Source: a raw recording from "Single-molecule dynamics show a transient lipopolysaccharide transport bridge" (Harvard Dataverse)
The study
The authors label one Lpt subunit at a time (LptA, B, C, D or E) in bacteria, inferred to be live Escherichia coli, and record single-molecule TIRF movies to follow the motion and lifetime of spots. By general knowledge, these proteins carry LPS from the inner to the outer membrane.

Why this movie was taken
It is one of many recordings comparing cells with and without arabinose induction of an LptC-LptA fusion; this is the uninduced control. Yellow to white is fluorescently labelled LptB, the cytoplasmic ATPase of the inner-membrane complex (tag and dye unknown; subunit inferred from strain number). Blue is cell bodies from one inverted phase-contrast still taken about 19 s earlier and repeated in every frame, so it cannot show change and may be offset. No stimulus is recorded. 150 frames, 0.10 s apart, 0 to 15.2 s of a 41 s recording; 30.7 µm crop, 0.080 µm per pixel. TIRF lights only the coverslip side. Smoothed, static background subtracted, fixed contrast, no bleach or drift correction. Spots can vanish by bleaching, blinking or leaving the lit zone; some may be dye on the glass.

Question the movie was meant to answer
How do labelled LptB spots behave, moving or staying in place, in cells where the fusion is not induced, for comparison with induced cells?

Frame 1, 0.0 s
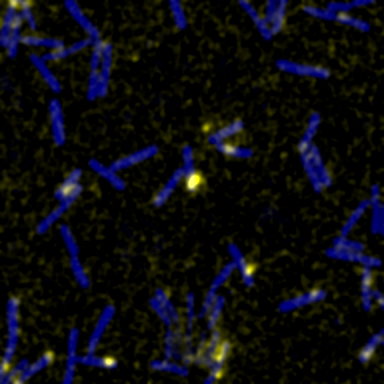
These rod-shaped cells, probably live *E. coli*, must keep supplying LPS to the outer leaflet of their outer membrane. From other work, two LptB subunits sit on the cytoplasmic face of LptF and LptG in the inner membrane. Their ATP hydrolysis drives LPS out of that membrane and along a periplasmic bridge of LptC, LptA and LptD to the surface, where LptD and LptE insert it. LptB motion can therefore hint at assembly: an unbridged inner-membrane complex should diffuse, whereas one joined to the slow-moving LptD-LptE should be held nearly still. LptB lost from its complex would move faster through the cytoplasm and probably blur. This uninduced control gives the baseline against which the LptC-LptA fusion will be judged.

At the start, detectable LptB is sparse: a few cells carry a compact spot, near a pole or along the side, while many show only faint haze or none, which does not mean they lack LptB, since only labelled molecules near the coverslip are seen. The brightest spot lies just beside two touching cells, so it could be several labels together, an offset cell-associated signal or dye on glass. One frame cannot tell bridged from diffusing complexes; persistence and displacement must do that.

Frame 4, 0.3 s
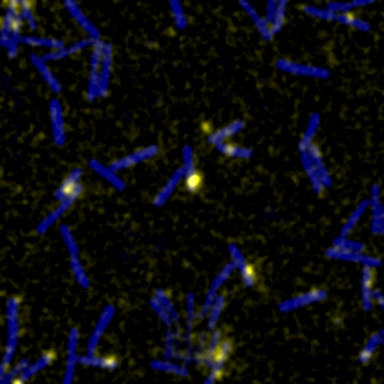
Several LptB spots hold their position over these 0.3 s, as expected if their complexes are tethered to the outer membrane, but the interval is too short to prove bridging. Inner-membrane proteins of E. coli have diffused at about 0.05 µm²/s (a large respiratory complex) to 0.4 µm²/s (a small model protein) in other work (PMC4276291). At the slow end, an unbridged complex would move only about 0.1-0.2 µm here, close to what can be resolved. The spots on the side of the short cell above the crowded cluster, on the lower cell of the V-shaped pair and near the pole of the isolated rod all persist this way.

One LptB spot travels about 0.6 µm along its cell near the upper edge, passing through intermediate positions at 0.1 and 0.2 s without losing brightness. That fits one mobile LptB complex, at roughly 0.1 µm²/s, better than two fixed molecules changing in relative brightness.

Well away from any outlined cell, a spot brightens and nearly disappears within about 0.2 s. It is probably stray label briefly touching the glass, so brief spots cannot automatically be read as LptB leaving its complex.

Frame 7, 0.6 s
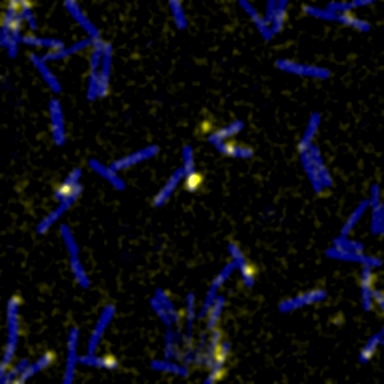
LptB now shows two behaviours side by side. On the short cell above the crowded cluster and on the lower cell of the V-shaped pair, it stays within roughly one spot width, so these molecules have now held for 0.6 s. That fits complexes tethered through a bridge, but a slowly diffusing inner-membrane complex is not yet excluded. Near the isolated rod's pole LptB also keeps its place.

In the clump of cells near the left side, a broad LptB spot tightens and its centre drifts about 0.25 µm. A single complex taking that path would be moving at roughly 0.05 µm²/s, plausible for an unbridged membrane complex. Equally, one of two overlapping labels may have gone dark, shifting the centre without real motion.

The mobile LptB near the upper edge slows at about the point it had reached and is still there, somewhat dimmer, at 0.6 s. It may have paused, or it may simply be moving less within this short time. Dimming could reflect blur, blinking or a change of height in the lit zone, so it does not show complex disassembly.

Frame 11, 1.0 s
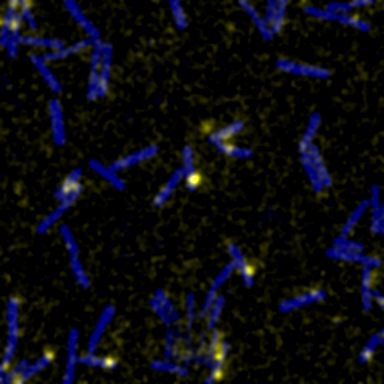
The LptB spot on the side of the short cell above the crowded cluster has now stayed put for a full second, strengthening the case that its complex is held in place. At 0.05 µm²/s, an unbridged inner-membrane complex would typically wander about 0.3 µm along the cell in that time, and this spot shows less. A bridge to LptD-LptE is the likely anchor, though a chance pause, a cluster or dye stuck to glass would look similar.

In the left-hand clump, the bright LptB spot holds until 0.8 s, then drops within one frame to a broader, dimmer signal centred about 0.3 µm away. So abrupt a loss fits one label bleaching or blinking beside others, so the earlier drift there is now weaker evidence for diffusion.

The brightest spot, beside two touching cells, loses its elongated end between about 0.7 and 1.0 s, and its centre shifts slightly the other way. One of several labels going dark would do this, which favours a cluster or aggregate there over one transport complex. Near the isolated rod's pole, LptB simply holds its site and brightness.

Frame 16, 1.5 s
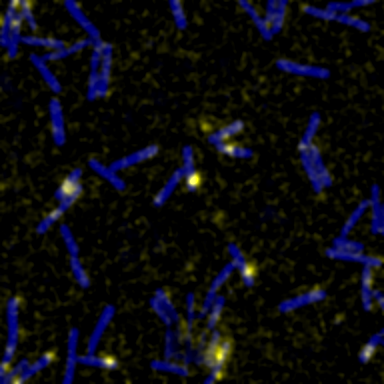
LptB on the short cell above the crowded cluster remains anchored: through 1.5 s it stays within about 0.1 µm of its starting place, with no stepwise loss of signal. An inner-membrane complex diffusing at 0.05 µm²/s would typically have wandered about 0.4 µm along the cell, so tethering, probably through a bridge to LptD-LptE, is now more likely than slow diffusion. An immobile cluster or stuck dye remains possible. LptB on the lower cell of the V-shaped pair also stays put.

In the left-hand clump, LptB signal becomes compact and bright again by 1.5 s, so its earlier drop was not simply the permanent bleaching of all its label. On the clump's lower cell, dark until now, compact LptB appears at 1.4-1.5 s with no track leading in. Blinking, or LptB entering the lit zone, fits both.

In the crowded cluster, a haze nearly 2 µm wide spreads around a persistent spot at 1.4-1.5 s. This could be mobile LptB blurring within an exposure, but overlapping or defocused labels in these crowded cells are equally plausible.

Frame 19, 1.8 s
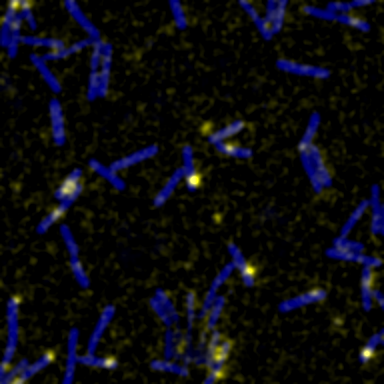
LptB on the short cell above the crowded cluster still does not wander, now for 1.8 s, and the molecule on the lower cell of the V-shaped pair also holds. Near the isolated rod's pole, LptB has kept one site throughout without a clear dark period, as a tethered complex or a small polar cluster would. LptB newly seen on the lower cell of the left-hand clump also stays where it appeared.

At the end of the cell near the lower right edge, elongated LptB signal tightens into a brighter spot by 1.8 s. A mobile complex may have slowed there, but one label brightening beside another would look the same. The haze in the crowded cluster thins into patches, which does not distinguish mobile LptB from overlapping labels.

Two faint spots outside the outlined cells, one beside the V-shaped pair, also keep their positions throughout. They are probably label on the glass, so immobility over a few tenths of a second cannot by itself establish a bridge.

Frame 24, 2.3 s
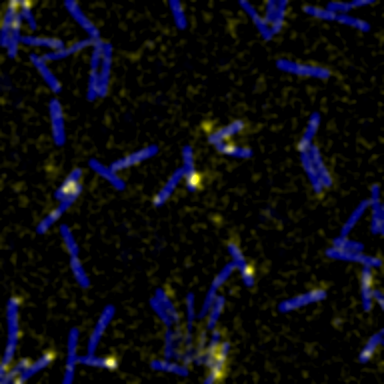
LptB on the short cell above the crowded cluster still behaves as if its complex is anchored. It stays within about 0.1 µm of its site through 2.3 s, when free diffusion at 0.05 µm²/s would typically carry it nearly 0.5 µm along the cell, and its brightness is essentially unchanged. LptB on the lower cell of the V-shaped pair also holds.

At the end of the cell near the lower right edge, LptB signal stays bright until about 2.0 s, then weakens without a visible track away, leaving the dimmer signal that was there before. Bleaching, blinking or defocus of one label beside another fits that better than a mobile complex travelling along the cell, and it weakens the earlier suggestion that one had slowed there. Near the isolated rod's pole, LptB is still at its site at 2.3 s. So label that goes dark in one cell while another stays lit says little about how long either bridge lasts.

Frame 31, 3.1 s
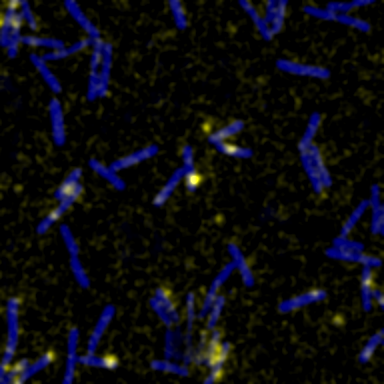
The longest-lived bright LptB on the short cell above the crowded cluster stays at its site until 2.7 s and is gone by 2.9 s, with no track leading away. Failure of its bridge alone should not do this: a freed inner-membrane complex diffusing at 0.05 µm²/s would move only about 0.1 µm in that gap and should still be visible nearby. Bleaching or blinking is therefore the likeliest cause. LptB leaving LptF and LptG for the cytoplasm, where it would blur, remains possible, as does dye leaving the glass. The dwell of at least 2.7 s is thus a minimum for any tether, not its lifetime.

LptB on the lower cell of the V-shaped pair still holds its site at 3.1 s, consistent with a tethered complex. In the left-hand clump, LptB signal weakens from 2.7 s without obvious displacement.

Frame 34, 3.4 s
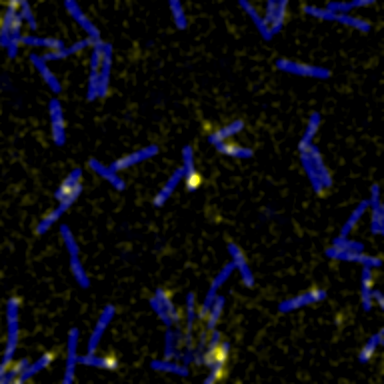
LptB on the lower cell of the V-shaped pair is still anchored at 3.4 s and as bright as before. Free diffusion at 0.05 µm²/s would typically have carried it almost 0.6 µm along the cell by now, so a bridge to LptD-LptE remains a good explanation, without excluding an immobile cluster or stuck label.

In the left-hand clump, LptB on the lower cell is distinct at 3.3 s and gone 0.1 s later. The compact signal in the upper part of the clump sharpens at the same time, but it lies over 2 µm away, much too far for one membrane complex to travel in a frame. Bleaching or blinking is likelier, with release into the cytoplasm possible.

Near the isolated rod's pole, LptB holds its place without a break. The spot outside that cell, probably dye on the glass, flickers in place, so signal gaps need not mean the transport complex is turning over.

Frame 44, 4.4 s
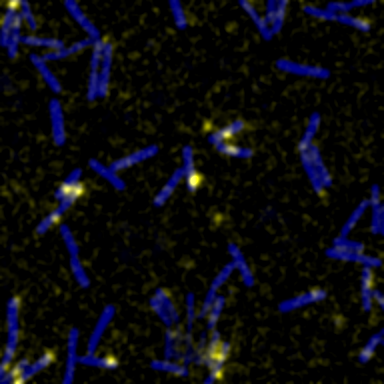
In the left-hand clump, an LptB complex seems to be caught in the act of settling. From 3.6 s a second, weak signal emerges below the first upper site and moves about 0.6 µm to one side over 0.4 s. It then brightens and stops, and from 4.0 to 4.4 s it holds its new place about 0.9 µm from its neighbour. A mobile molecule should look dimmer because it blurs, and its rate, near 0.08 µm²/s, suits an unbridged inner-membrane complex. Capture by an LptD-LptE-anchored bridge would explain the stop, though crowding, a cluster or a second label waking are not excluded. Two upper sites also mean that overlapping labels could have caused the 0.25 µm drift seen earlier.

On the clump's lower cell, LptB returns by 3.6 s to about where it vanished and stays there. Blinking of a held complex explains that more simply than release and replacement. On the upper cell of the V-shaped pair, LptB turns from haze at 4.1 s into a compact spot. A mobile complex may have become tethered, but no track leads in, so recovery from a dark state is as likely.

LptB on that pair's lower cell remains anchored through 4.4 s.

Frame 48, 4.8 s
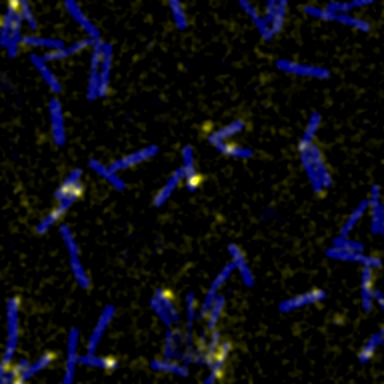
A weak LptB spot at the cell end on the upper left of the crowded cluster brightens, from 4.6-4.7 s to a peak at 4.8 s, with no track leading to it. The dim signal there has kept its place since the start, so a second label waking beside it, or a second LptB entering the lit zone, is the simplest account. The short cell above the cluster, whose LptB was lost by 2.9 s, stays dark, which favours bleaching of that label or departure from the lit zone over a short blink.

On the upper cell of the V-shaped pair, the compact LptB seen at 4.4 s falls back to haze by 4.5 s. Any pause there was therefore brief, and my suggestion of newly formed tethering is weakened. Its neighbour on the lower cell keeps its site at 4.8 s, when diffusion at 0.05 µm²/s would typically have carried it about 0.7 µm.

In the left-hand clump, both upper LptB sites stay about 0.9 µm apart, so the newly arrived molecule has now been held for about 0.8 s.

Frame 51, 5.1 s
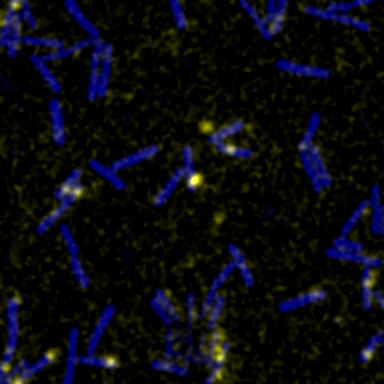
The LptB burst at the cell end on the upper left of the crowded cluster is brief. It is bright at 4.8 s, drops sharply by 4.9 s and by 5.1 s is back to the dim spot that was there before, with no track along the cell. A dim, held label briefly joined by a brighter one fits, as does LptB passing shallowly through the lit zone. The short cell above the cluster remains dark.

In the left-hand clump, the lower cell's LptB fades by 5.0 s without visible displacement and is already partly back at 5.1 s, while the two upper sites persist. LptB on the lower cell of the V-shaped pair also stays, now through 5.1 s. Losing signal in place while neighbours remain points to individual labels going dark, although local release into the cytoplasm is not excluded.

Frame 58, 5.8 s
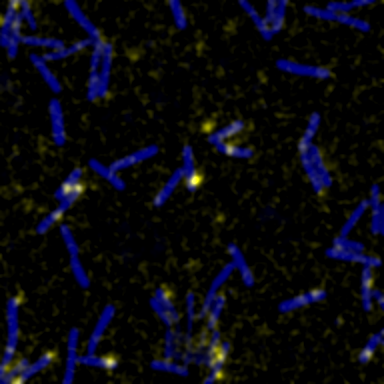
At the cell end on the upper left of the crowded cluster, LptB lights up in another brief burst, this time at more than one point along the cell. The weak spot at the cell end is joined by signal stretching along the cell at 5.5 s. By 5.6 s there is a bright, compact spot about 0.9 µm away; it fades at 5.7 s, and by 5.8 s only the weak end spot remains. One molecule going out and back would need roughly 1 µm²/s, far above the 0.05 used for a membrane complex, and the weak spot keeps its place meanwhile. Two LptB molecules are therefore likelier, one dim and held, the other appearing transiently nearby by blinking or entering the lit zone. A fast excursion of LptB freed from its complex is possible, but it should blur rather than sharpen.

In the left-hand clump, the lower cell's LptB recovers by 5.2 s and is still at that site at 5.8 s, again favouring a blinking label on a held complex. Of the clump's upper sites, one stays while the other, held since 4.0 s, has shifted about 0.3 µm by 5.8 s without dimming much. Its tether may have given way after about 1.7 s. LptB on the V-shaped pair's lower cell keeps its position.

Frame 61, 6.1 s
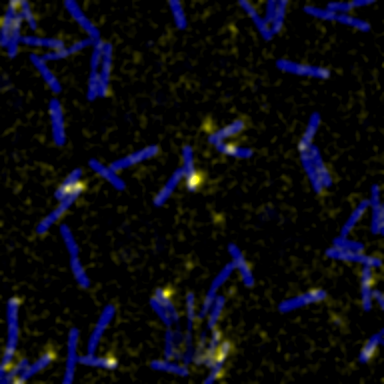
In the left-hand clump, the LptB that had stood still since 4.0 s is now moving. Between 5.6 and 6.1 s it goes about 0.45 µm along its cell's long axis with its brightness nearly unchanged, so one of two overlapping labels going dark is a poor explanation. A complex released from its anchor and diffusing again in the inner membrane fits, while its upper neighbour stays fixed and serves as a local reference.

LptB on the clump's lower cell goes dark in place: its spot is clear at 5.9 s, weaker at 6.0 s and gone by 6.1 s, with no track away. It has now vanished and returned near one site more than once, so a blinking label on a held complex remains the simplest account, though local release is not excluded. LptB on the lower cell of the V-shaped pair is still held.

At the cell end on the upper left of the crowded cluster, LptB changes from a weak signal at 5.8-5.9 s to a compact, brighter spot by 6.0-6.1 s. A mobile complex may have been captured, but no path leads in, so recovery from a dark state is as likely.

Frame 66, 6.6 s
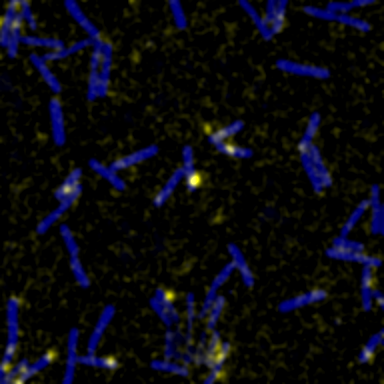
The mobile LptB in the left-hand clump does not simply go dark where it was held. It travels on to about 0.6 µm from its resting place by 6.3 s and only then disappears, by 6.4 s, while its neighbour keeps its position. Its path since 5.6 s corresponds to roughly 0.08 µm²/s, as for an unbridged inner-membrane complex, so arrival, a hold of about 1.6 s and departure are all seen for what is probably one molecule. The final loss still looks like bleaching, blinking or leaving the lit zone. LptB on the clump's lower cell, lost by 6.1 s, has not returned.

At the cell end on the upper left of the crowded cluster, LptB holds its site to 6.4 s, then shifts about 0.3 µm by 6.5 s and stays there at 6.6 s, when most of its brightness has returned. A briefly untethered complex could make such a step, though at 0.05 µm²/s it would typically cover only 0.1-0.15 µm. A change between two overlapping labels remains possible.

LptB on the V-shaped pair's lower cell has now held for 6.6 s.

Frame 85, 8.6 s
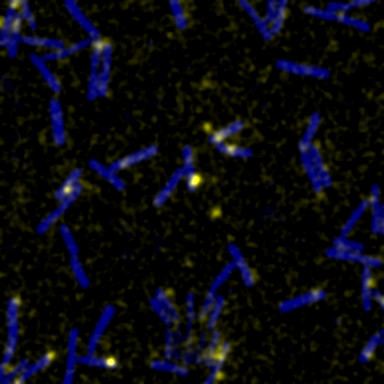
LptB on the lower cell of the V-shaped pair remains held through 8.6 s, when free diffusion at 0.05 µm²/s would typically have moved it about 0.9 µm along the cell. On the upper cell, compact LptB is bright at 7.5 s, weak at 8.0-8.3 s, then stronger about 0.7 µm away by 8.6 s. An unbridged complex could cover that distance, but two labels lighting in turn are equally plausible without a track.

In the left-hand clump, a second upper LptB spot appears near 7.8-8.0 s and fades again. At the cell end on the upper left of the crowded cluster, LptB dims, then from 7.1 to 7.5 s is bright about 0.5-0.6 µm further along the cell than at 6.4 s, and fades by 8.0 s. So its 6.6 s signal did not mark stable capture, and LptB there is probably mobile or present as several molecules.

Well outside the cells, a faint spot that had sat still since about 1.4 s jumps about 0.5 µm at 7.0-7.1 s, becomes brighter and holds its new place to 8.6 s. It is probably label hopping between sites on the glass, or one label replaced by another. Neither a long dwell nor a single step therefore proves anything about a bridge.

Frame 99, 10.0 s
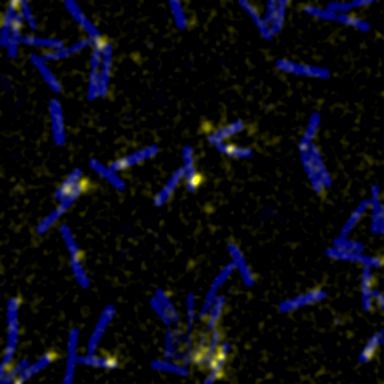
LptB on the lower cell of the V-shaped pair stays at its site through 10.0 s, when free diffusion at 0.05 µm²/s would typically have moved it about 1 µm along the cell. A bridge to LptD-LptE remains its likeliest anchor, with an immobile cluster or stuck label not excluded. On the upper cell, by contrast, LptB slides about 0.5 µm toward the junction between 8.6 and 8.9 s, in successive small steps, and is only faint by 9.0 s. That short track, near 0.1 µm²/s, fits an unbridged complex.

In the upper-left group, LptB appears at a cell end at 8.4 s and wanders back and forth over about 0.6 µm through 10.0 s, mostly without dimming, which also fits a mobile complex kept near the pole. In the left-hand clump, a second LptB spot holds from 9.1 to 10.0 s about 1.3 µm from its neighbour. It lies close to where the moving molecule vanished at 6.3 s, not at that molecule's earlier resting place. At the crowded cluster's upper-left cell end, brief bursts again appear beside a dim held spot.

The off-cell spot, probably label on glass, jumps another 0.6 µm at 9.7-9.8 s and dims. It had dwelt there over 2.5 s, so lifetime alone cannot identify bridged complexes.

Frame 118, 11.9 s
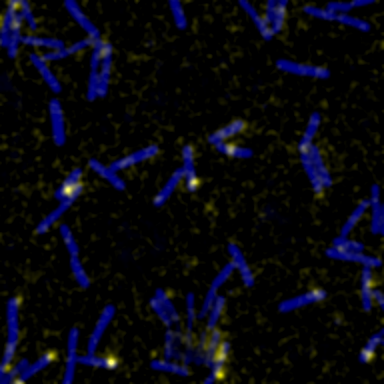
LptB in the brightest spot, beside the two touching cells, loses much of its signal abruptly: it stays intense to 11.0 s, then is distinctly dimmer by 11.3 s and holds near that lower level to 11.9 s. A second partial drop, after the smaller one before 1.0 s, fits labels bleaching or going dark one at a time. The remaining signal lies about 0.2 µm from the old centre, as it would if the labels were not quite co-located. That favours a cluster, or aggregated label on glass, over one transport complex.

In the left-hand clump, right-hand LptB leaves its site at about 10.4 s and shifts roughly 0.4 µm back toward its neighbour by 11.0 s, still bright, before it is lost as a distinct spot by 11.2-11.3 s. This looks like renewed diffusion of an unbridged complex followed by loss of its label. The neighbour flickers brighter at 11.1 and 11.7 s, but a merger would need nearly 1 µm in one frame, so independent blinking is likelier.

LptB on the lower cell of the V-shaped pair remains held to 11.9 s. The faint off-cell spot beside that pair, probably label on glass, is lost by 11.0 s.

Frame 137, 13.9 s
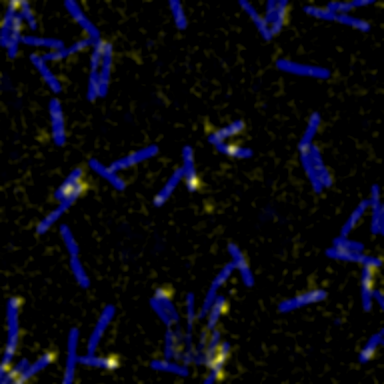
LptB appears on a cell at the upper right of the crowded cluster, dark at 12.2 s and moderately bright at 12.4 s. From 12.5 to 13.2 s the spot is brighter, broader and centred about 0.2-0.3 µm to one side. By 13.3 s it is again dimmer and narrow, back where it first appeared, and it stays there to 13.9 s. That return favours two labels, one held since 12.4 s and another joining for about 0.8 s, over one complex diffusing away. With no track leading in, labels waking or LptB entering the lit zone are likelier than capture of a mobile complex.

At the cluster's upper-left cell end, LptB gives another burst at 13.6-13.9 s. In the left-hand clump, right-hand LptB returns by 13.9 s as its neighbour is weaker than at 11.9 s, again favouring independent labels over a merger. The off-cell spot beside the V-shaped pair also returns, weaker, at about 12.1 s, so even label on glass can be dark for a second and recover.

LptB on the V-shaped pair's lower cell holds through 13.9 s, against roughly 1.2 µm expected from free diffusion.

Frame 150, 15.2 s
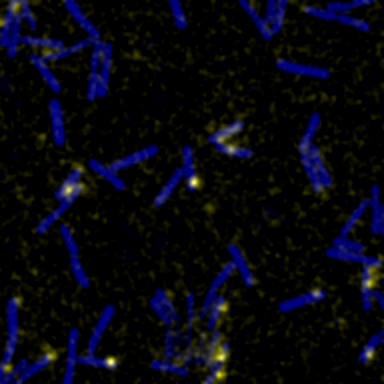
LptB on the upper cell of the V-shaped pair appears again. It is only haze to 14.3 s, becomes compact near the junction at 14.4-14.5 s, weakens at 14.6-14.7 s, and is compact once more about 0.3 µm away at 14.8-14.9 s before fading, still visible, to 15.2 s. A mobile complex that moved and paused would do this, but two labels lighting in turn would too. LptB on the lower cell is still in place at 15.2 s, against about 1.2 µm expected from free diffusion, so stable tethering remains likely.

In the left-hand clump, right-hand LptB brightens at 14.4-14.5 s and is weak by 15.0 s while its neighbour stays, again pointing to independent labels. LptB at the crowded cluster's upper right keeps the position it has had since 13.3 s, as a held molecule would.

These uninduced cells thus show long-held LptB alongside mobile and intermittent signal. Without induced cells, this movie cannot show what the fusion changes.

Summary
LptB's ATP hydrolysis drives LPS out of the inner membrane and, in the model from other work, along an LptC-LptA-LptD bridge to the surface (PMC8727689). A bridged complex should barely move, while an unbridged one should diffuse. On the lower cell of the V-shaped pair, LptB keeps its site from 0.0 to 15.2 s, with a spread of only about 0.04 µm once the shared drift of about 0.1 µm is removed. Free diffusion at 0.05 µm²/s would typically have carried it about 1.2 µm. LptB on the short cell above the crowded cluster holds until 2.7 s, vanishes by 2.9 s without a track and does not return. In the left-hand clump, one LptB moves in at 3.6-4.0 s, stops for about 1.6 s, then travels 0.6 µm from 5.6 to 6.3 s and is lost: probably a mobile complex captured and released. Shorter tracks at about 0.1 µm²/s occur near the upper edge (0.0-0.3 s) and on the V-shaped pair's upper cell (8.6-8.9 s). The brightest spot loses signal in two drops, by 1.0 and 11.3 s, as a multi-label aggregate would.

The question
The movie answers largely for this one field. Most LptB spots that can be followed stay in place, so immobile LptB exists without fusion induction. The V-shaped pair's lower cell and the isolated rod's near-pole site show this throughout 0.0-15.2 s. A minority move, at roughly 0.08-0.13 µm²/s. Fast molecules blur and give short tracks, so the mobile fraction is probably undercounted. Confinement without a bridge also occurs in this envelope: TonB stays within about 0.27 µm (PMC5147803), but the held LptB is tighter than that. LptD's surroundings are a plausible anchor, since outer-membrane proteins and LPS are immobile in other work (PMC11912417). Off-cell spots also persist and even jump 0.5-0.6 µm (7.0 and 9.7 s), so neither immobility nor a single step proves what a bridge is doing, and disappearance does not give its lifetime. Tracked the same way, about 9% of longer tracks were mobile here, 24% in another uninduced recording and 7-9% in two induced ones. Recordings of the same condition differ too much for these few to show an effect of the fusion.

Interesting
1. Several long-lived LptB sites lie at or near cell ends, including the isolated rod and the short horizontal rod at lower left (0.0-15.2 s). Yet in other work new LPS is inserted along the cell body and septum, not at old poles (PMC11898776). These might be idle complexes retained there, or polar aggregates. Confidence is moderate for the location, low for the cause. Map LptB and LptD together against old and new poles, and test an ATPase-dead LptB.

2. In the left-hand clump, LptB arrives, holds for about 1.6 s and leaves (3.6-6.3 s) with its brightness nearly unchanged on departure. This could be one bridge forming and breaking. Confidence is moderate that the molecule moved, low that a bridge caused the hold. Imaging LptD and LptB in two colours would show whether holds coincide with LptD, and blocking the LptC-LptA contact should shorten them.

3. LptB reappears at the clump's lower-cell site at 3.6 and 5.2 s after going dark. Blinking is likeliest (moderate confidence), but an anchored complex could exchange LptB. Two-dye labelling would test this: a colour switch at one site would indicate exchange, while fixed cells would give the blinking rate.

